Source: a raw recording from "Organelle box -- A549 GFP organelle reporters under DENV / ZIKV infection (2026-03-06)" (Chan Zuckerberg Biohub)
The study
Live A549 human lung adenocarcinoma cells, each well carrying one GFP-tagged organelle marker (MAP4, TOMM70, VPS35, ATG101, ATP1B3 or PEX3), were imaged in 3D every 6 h on a spinning-disk confocal with Dengue virus, Zika virus or no virus (two uninfected wells).

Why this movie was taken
It is one field of a systematic collection, not chosen for what it shows. For this marker there are 9 Zika fields (well D5), 9 Dengue fields (C5) and 18 uninfected fields (A5, B5); fields of one well may overlap and are not independent replicates. This one is from Zika well D5. Left: GFP-tagged ATP1B3, a plasma membrane marker, as a maximum projection that may not span the cells' whole depth, shown at reduced size with gamma 0.7 and fixed contrast; the brightest parts can saturate. Right: label-free phase, one plane, of the same field. 0.353 µm per pixel. Four frames, at 0, 6, 12 and 18 h after the first; filming began a few hours after virus was added, dose not given. No channel reports which cells are infected. Cells can move, divide or detach unseen between frames. No correction for bleaching, drift or focus was added.

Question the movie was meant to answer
In a well given Zika virus, do the distribution and brightness of the ATP1B3 reporter, and the cells' shape, number and arrangement, change over 18 h, and if so how, compared with uninfected wells?

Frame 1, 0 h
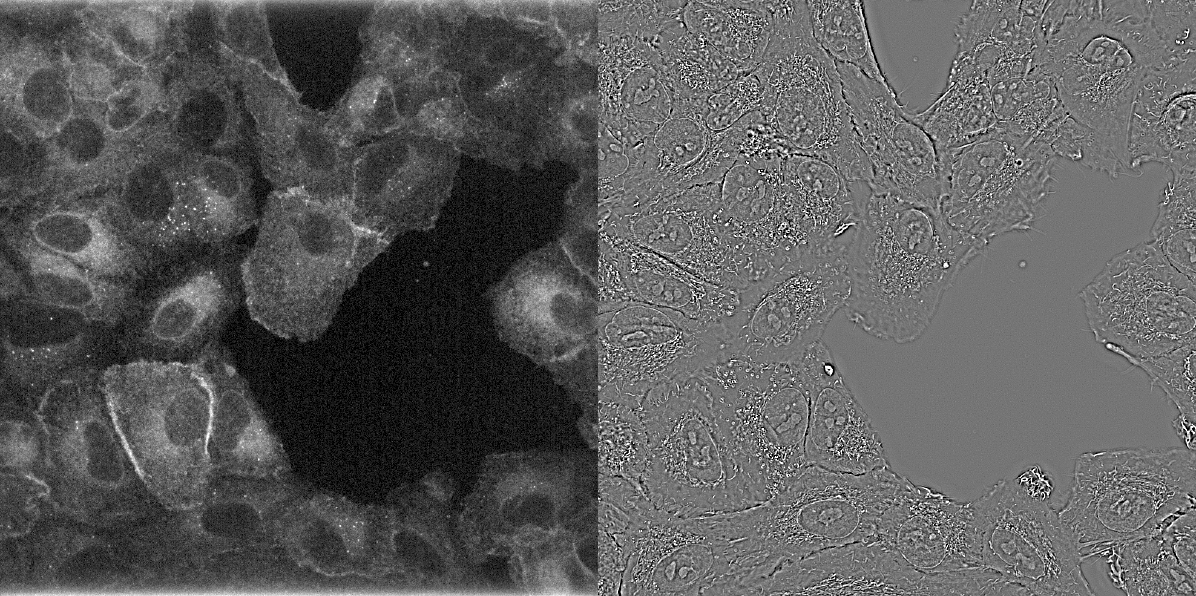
These A549 cells form an epithelial-like sheet and carry GFP-tagged ATP1B3, the β3 subunit of the Na⁺/K⁺-ATPase. From other work, β subunits pair with the catalytic α subunit in the ER, which lets the pump leave through the Golgi for the plasma membrane, where it exports Na⁺ and imports K⁺. Zika virus replicates on remodelled ER membranes and buds into the ER, so infection could disturb this route. The experiment asks whether reporter location or cell condition then changes.

At this first time point, a few hours after virus was added, the sheet looks largely healthy: cells are flat and spread, with clear nuclei and nucleoli in phase, and those bordering the cell-free gap extend thin lamellae. ATP1B3 covers the cell surfaces and is brightest along some cell–cell contacts, where two membranes probably stand edge-on or overlap. Several cells also hold a perinuclear pool and a nuclear rim, consistent with reporter in the ER and Golgi, and others contain puncta, possibly endosomes or lysosomes. Levels differ widely between neighbours, which may simply reflect uneven expression. One granular, compact body beside the gap may be a dying cell, but nothing here identifies infected cells, so this is an early reference rather than a pre-infection baseline.

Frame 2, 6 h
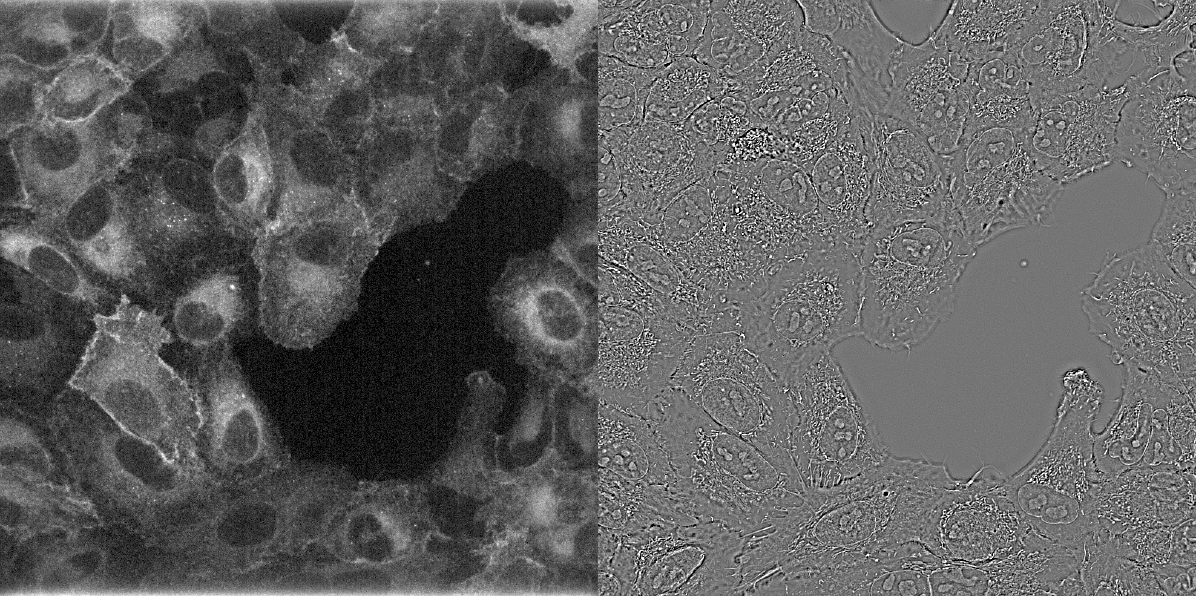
The sheet is closing its gap. Cells advance from several sides, narrowing the main opening and nearly filling the upper notch, as A549 cells can do by spreading, crawling and dividing. One cell at the lower margin now extends a process into the space, tipped with granular material. The compact body seen nearby earlier may have been carried there, so I would not count it as a death.

ATP1B3 still reaches the plasma membrane. What is probably the same bright cell that had smooth, intense contacts has shifted and now has a jagged, ruffled border rich in reporter, suggesting remodelled contacts and active motility. Several cells hold strong juxtanuclear pools with nuclear rims, and one nucleus is indented beside its pool. Zika replication compartments can do this in other work, but similar pools were present at 0 h, and ordinary ER–Golgi reporter would look alike. Nuclei and nucleoli remain clear, with no widespread rounding, so any infection has not visibly damaged the sheet.

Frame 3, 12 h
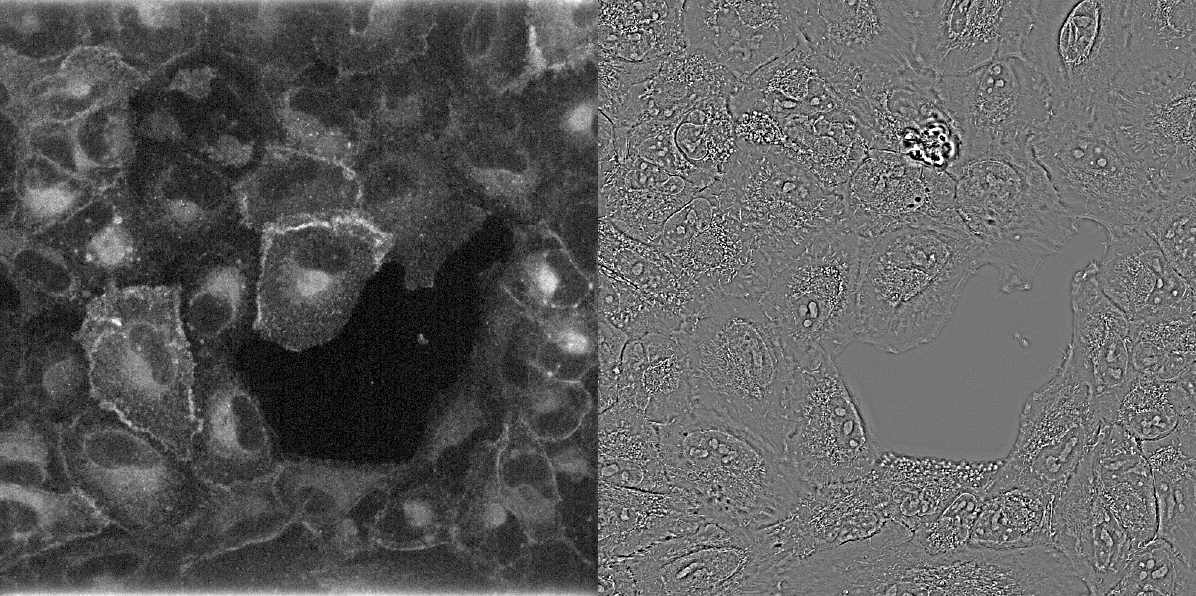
By 12 h the reporter has become more concentrated at two sites in several cells. The leading cell above the gap again outlines its rear and side borders strongly with ATP1B3, though not its free edge; at 0 h it had one bright rear contact, which was weak at 6 h. Overlapping or ruffled membranes, or stabilised contacts holding the pump, could explain this, so surface delivery has probably not failed.

Its diffuse perinuclear pool has also condensed into a compact mass against the nucleus, and similar masses now stand out at the right and left of the sheet. Compact round foci have about doubled per cell area since 6 h, while four uninfected fields show no such doubling over this interval. That favours a link to the infected well, and in another human cell line Zika compacts the ER around the nucleus by 12 h after infection [PMC8699624]. Golgi reporter would look similar, though, and some uninfected cells hold such pools too. A group of cells at upper left has turned dim, each keeping only a central patch of reporter; low expression, lost surface pump or limited projection depth could all do this.

The sheet keeps closing its gap, mainly from the right and upper right, while the leading cell's own front barely moves. A refractile, blebbed cluster now lies among the upper cells, probably a dying cell or its remains, while its neighbours stay spread with clear nuclei. Granular clusters occur in uninfected fields as well, so one body does not establish viral killing.

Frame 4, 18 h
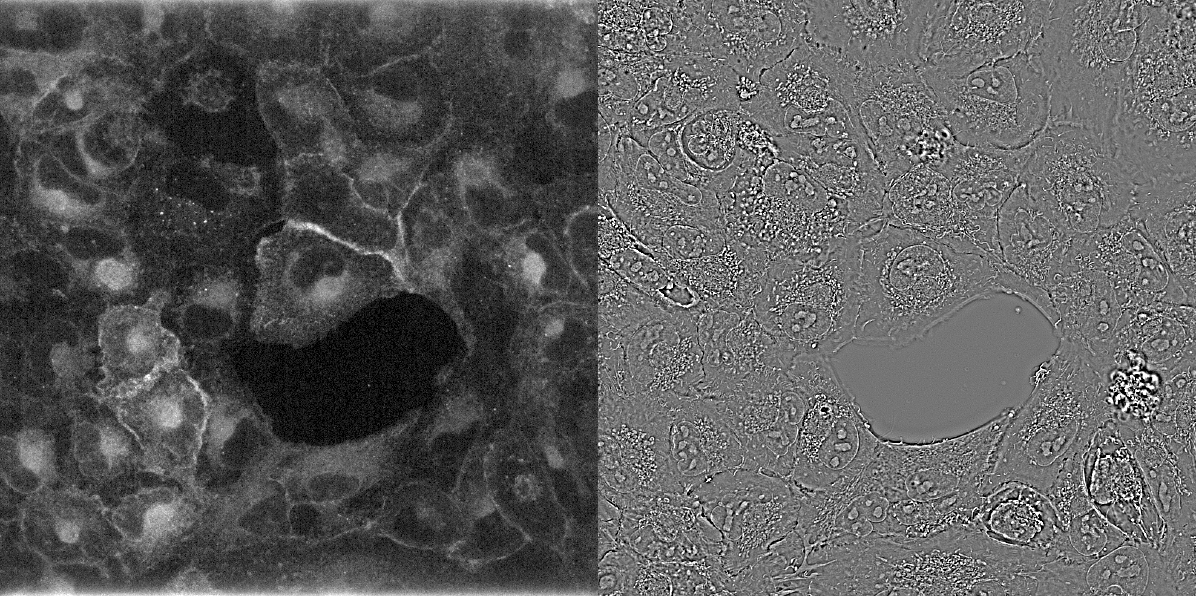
ATP1B3 now gathers beside more nuclei, and the first cells show coarse internal change. Compact foci have risen again, while four uninfected fields stay flat or lose them. In the leading cell the pool sits in a notch of a kidney-shaped nucleus, and its rear contact stays bright, so reporter persists at the surface. Two cells lower right have become strongly refractile. One, probably the cell that held a compact pool there at 12 h, now has a fainter one; the other holds reporter in a ring about 9 µm wide. A dim upper-left cell has a similar ragged ring, and another below it is packed with coarse granules or vacuoles. In other human cells, Zika gathers ER into a ring or ball beside a bean-shaped nucleus by 24 h after infection [PMC8699624], so pools, notch and rings fit that compartment better than before. A Golgi around the centrosome remains possible, since a few uninfected cells also pair a pool with an indented nucleus.

Where one large, jagged-bordered bright cell lay left of the gap, two smaller cells of similar brightness now share a reporter-rich contact. They are most simply daughters of a division between frames, although a reporter line already crossed the large cell at 12 h, so an overlapping neighbour is possible.

The leading cell's front draws back by roughly 4 µm, while neighbours seal the right-hand notch and spread up from below, leaving a smooth, rounded edge, perhaps under actomyosin tension. The upper blebbed cluster appears to persist, shrunken, so the larger one now on the right is probably a separate death or debris from out of view. Most cells remain attached with clear nuclei: damage is local, and no channel shows which cells are infected.

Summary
ATP1B3 is the β subunit of the Na⁺/K⁺-ATPase. From other work, it pairs with the α subunit in the ER and travels through the Golgi to the plasma membrane [PMC8192048]. At 0 h the reporter lay across cell surfaces, brightest at some contacts, with mostly diffuse perinuclear pools in several cells. By 6 h the sheet was closing its gap, and one bright cell's smooth contacts had become ruffled. At 12 h compact juxtanuclear pools stood out in several cells, including the leading cell, which again outlined its rear and sides. By 18 h such pools were more widespread, the leading cell's lay in the notch of a kidney-shaped nucleus, and two cells held the reporter as a ring. Two smaller bright cells had replaced a larger one, probably after an unseen division. The main gap shrank by about 70%, mostly from the right and below, while the leading cell's front stayed nearly in place. Blebbed clusters at 12 and 18 h and two refractile cells at 18 h suggest local damage, but most cells stayed attached.

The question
Partly answered. Distribution changed: compact ATP1B3 foci rose from about 0.6 to 5.6 per 10,000 µm² of cells (a few are contact spots), and rose less steeply in a second Zika field of the same well. In four uninfected fields they stayed flat or fell. Surface signal persisted in many cells. Typical reporter brightness over the cells peaked at 6 h and ended about 18% below its start. The second Zika field also slipped slightly after 6 h, whereas the uninfected fields held steady or rose from 6 to 18 h; so general bleaching is not a sufficient explanation, though focus and projection depth could contribute. Gap closure does not separate the wells: uninfected fields lost roughly 50–85% of their open area. A few cells became refractile or coarsely granular at 18 h, without widespread rounding or loss, but granular or blebbed cells also occur in uninfected fields. The pools, rings and notched nucleus fit Zika remodelling of the ER. Still, no infected cell is identified, the two Zika fields share one well, and some uninfected cells have pools beside indented nuclei, so viral cause is supported rather than shown.

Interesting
1. Compact ATP1B3 pools multiply beside nuclei, one in a nuclear notch (12–18 h), but do not multiply in the uninfected fields checked. They could be Zika-gathered ER retaining the pump subunit, or centrosomal Golgi. The relocation is clear, its identity uncertain. Test: stain for NS3 or dsRNA, calnexin, GM130 and pericentrin, comparing infected with uninfected cells.

2. Reporter forms a ring in a refractile lower-right cell and in a dim upper-left cell whose neighbours also show little peripheral reporter (18 h). In other human cells, the mature Zika compartment is often ring-shaped [PMC8699624], so these may be advanced infections with blocked export; low expression, dying cells or a limited projection depth could look similar. Low confidence. Test: label surface ATP1B3 without permeabilisation, alongside total GFP, calnexin and viral antigen, and follow secretory release of a cargo.

3. Rounded bodies line the lower gap margin at 12 h; by 18 h that edge is smooth. They may be blebs, vacuoles or droplets, followed by actomyosin smoothing. Cells in uninfected fields carry similar beads on their margins and later lose them, so this is probably ordinary edge behaviour rather than infection. Test: image every few minutes with membrane, lipid and F-actin dyes, with and without myosin inhibition.

